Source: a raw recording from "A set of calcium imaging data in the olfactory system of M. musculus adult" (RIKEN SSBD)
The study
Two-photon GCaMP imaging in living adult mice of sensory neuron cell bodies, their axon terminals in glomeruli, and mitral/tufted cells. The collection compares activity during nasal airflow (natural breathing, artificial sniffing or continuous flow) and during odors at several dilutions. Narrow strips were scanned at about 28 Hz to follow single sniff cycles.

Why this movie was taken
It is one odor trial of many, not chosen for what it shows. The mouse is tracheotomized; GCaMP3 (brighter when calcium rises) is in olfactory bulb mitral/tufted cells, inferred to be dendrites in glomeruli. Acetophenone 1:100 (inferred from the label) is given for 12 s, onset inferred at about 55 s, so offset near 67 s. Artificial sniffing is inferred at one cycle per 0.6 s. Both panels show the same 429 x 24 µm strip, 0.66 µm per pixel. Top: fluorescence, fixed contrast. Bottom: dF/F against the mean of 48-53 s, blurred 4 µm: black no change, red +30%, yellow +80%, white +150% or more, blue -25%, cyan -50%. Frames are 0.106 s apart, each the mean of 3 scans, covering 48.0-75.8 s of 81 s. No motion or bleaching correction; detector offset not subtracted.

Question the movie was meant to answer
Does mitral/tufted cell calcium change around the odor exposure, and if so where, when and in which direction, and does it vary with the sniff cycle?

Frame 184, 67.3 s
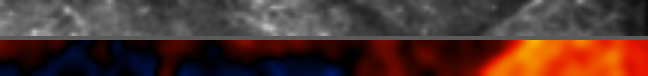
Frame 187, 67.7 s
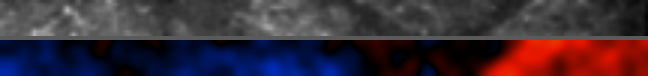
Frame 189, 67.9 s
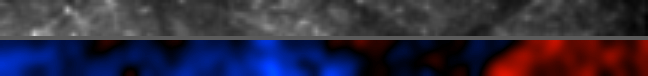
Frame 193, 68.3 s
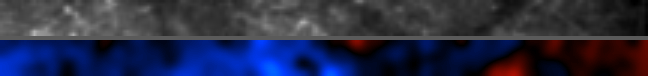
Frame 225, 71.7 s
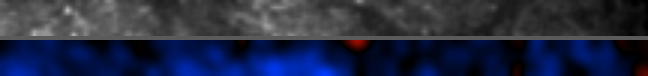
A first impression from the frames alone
Odor offset silences the airflow rhythm for about 2 s, and the deficit maps onto airflow-driven rather than odor-excited tufts. Seen: sniff-locked crests of about 26-31% continue to 67.0 s, those due near 67.6 and 68.2 s are missing, small swings return near 69.3 s at the old spacing and phase, and they grow to 71.8 s. The deficit is deepest where the pre-odor rhythm was strongest (correlation about 0.9 in four trials, from the notes), while the strongest odor responder goes only 5-8% below baseline. Inference: tufts that followed odor-laden inhalations one cycle earlier do not follow clean ones, so they could still burst. Odor may cross-adapt airflow-sensitive sensory neurons, or leave inhibition that cancels weak drive only. A brief flow disturbance at valve switching is another possibility.

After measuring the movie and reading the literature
After odor, airflow-driven bulb rhythm nearly stops
In four of four recordings with the same odor, the small calcium pulses that sniffs of plain air drive in part of the mouse olfactory bulb almost vanished for a few cycles after a 12-second odor ended, and were only partly back eight seconds later; the cause was not tested.

The cause cannot be settled here: there is no flow record, blank-valve trial, second odor or sensory-terminal imaging. What follows rests on four trials of one odor in one labelled field.

Before odor, each 0.60 s artificial sniff produces a small calcium pulse in the mitral/tufted neuropil, largest in the middle territory. During acetophenone the pulses grow, and the right-hand territory responds most strongly. At offset they collapse.

The gap is present in 4 of 4 trials: the last large crest falls at 66.8-67.0 s, none occurs near 67.6 s, and small crests reappear at 68.2-68.8 s with the old spacing. The falling fluorescence does not hide them. Fitting it out leaves 16-35% of the pre-odor rhythm in the middle, whereas real pre-odor rhythm added to the same decays is recovered at about 90%, never below 79%. So "silenced" is too strong. "About 2 s" is too short: the rhythm averages 26% at 68.0-69.3 s and 48% at 74.5-75.8 s, against never below 86% in matched pre-odor windows, and in the main trial it peaks at 60% then slips to about 40%. The mean signal also stays low.

The deficit follows pre-odor rhythm strength in 4 of 4 trials (r = -0.76 to -0.85), but that is expected whenever sniff-driven activity is lost: a region can lose only what it had. A simple burst-and-decay calculation predicts a drop of 2.3-4.9 times the rhythm amplitude; middle floors are 2.6-3.5 and strong-responder floors 2.3-4.9. Selective targeting of airflow-driven tufts is therefore not shown.

Could the data handling produce this? Each frame averages three scans over 0.106 s, which softens a 0.6 s rhythm equally before and after odor. The excerpt ends at 75.8 s, so full recovery is unseen. The unknown black level inflates percentages, but rhythm ratios share one denominator. The narrow strip cannot exclude a small focus change (structure correlation 0.84 in the main trial).

Adapted sensory input is my leading inference (about 35%), followed by sustained lower flow or slow washout (32%) and lingering inhibition (20%). Two results go against adaptation: rhythm loss is not greater where the odor response is greater, and early loss is similar in the middle and left territories, as a flow change would give. I withdraw regional differences as evidence against flow, since they did not survive the decay fit.

The nearest paper opened, PMC4585128, shows reduced odor responses for minutes after 30 s of odor, attributed to the sensory neurons. Left as new, within the passages I read, is the loss of plain-air pacing seconds after offset. The likely source paper could not be opened and may show it. Flow recording with blank-valve trials would decide first.

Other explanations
(a) Sustained lower nasal flow or slow washout after valve switching, ~32%. For: territories lose rhythm together, to 0.16-0.35 in mid and 0.17-0.30 at the left end. My earlier argument that retained fraction differs by region does not survive the decay fit: the strong responder gives 0.50, -0.01, 0.23, -0.58, too noisy to compare. Against: only that spacing stays near 0.60 s, which a weaker pump stroke would also allow. A one-to-two-cycle disturbance alone is unlikely (<5%), as the deficit persists at 75 s.
(b) Indicator nonlinearity or decay masking as main cause, ~8%. Masking is refuted for mid and left by injection. Nonlinearity may shrink small pulses at low calcium but cannot by itself make the undershoot.
(c) Focus shift, blood flow or bleaching, ~5%. For: structure correlation 0.84 in main; responder baseline drifts down to the end; no reference channel. Against: four repeats, start at offset, loss of rhythm as well as baseline.
(d) Selective targeting of airflow-driven tufts: the map is equally expected from a floor effect, so it is neither shown nor excluded.

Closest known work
Nearest opened: PMC4585128 (passages). 30 s odor lowers later glomerular responses to the same and similar odors for minutes, attributed to sensory-neuron adaptation. Same: prolonged odor reduces later drive. Left as new: the probe here is plain-air sniffing seconds after offset, with loss of its rhythm and an undershoot.
PMC8059884 (passages): suppressive mitral/tufted calcium nearly always accompanies reduced glutamate; adaptation is one proposed cause. Differs: 2-4 s odors, scored to 0.5 s after offset.
PMC6597857 (passages): artificial inhalation; some superficial tufted cells respond to clean air; small post-odor transients read as incomplete clearance. Differs: 0.25 Hz, no post-odor loss in the passages read.
PMC7378796 (passages): odor-free sniff-locking, partly mechanosensory. No post-odor loss in the passages read.
PMC3578271 (passages): juxtaglomerular OFF responses, a possible source of inhibition.
PMC8474650, PMC3610170: no post-odor airflow gap in passages read. PMC3027679: no match to my words. PMC4299258: not in the open collection. PMC7335155: title and opening only.

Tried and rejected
Decay masking the crests: rejected for mid and left territories by fit and injection control. One-to-two-cycle flow disturbance: disfavoured by the deficit at 75 s. Full silence for 2 s: rejected, a residue remains. Regional difference in retained rhythm as evidence against flow: withdrawn. Sparing of the strong responder: not supported after scaling by its own rhythm, and its locked amplitude is too noisy to judge. Duplicate frames and saturation: none. Gross lateral motion: rejected; small focus change not excluded. Per-column retained ratios in columns 24-48: unusable, denominator near zero.

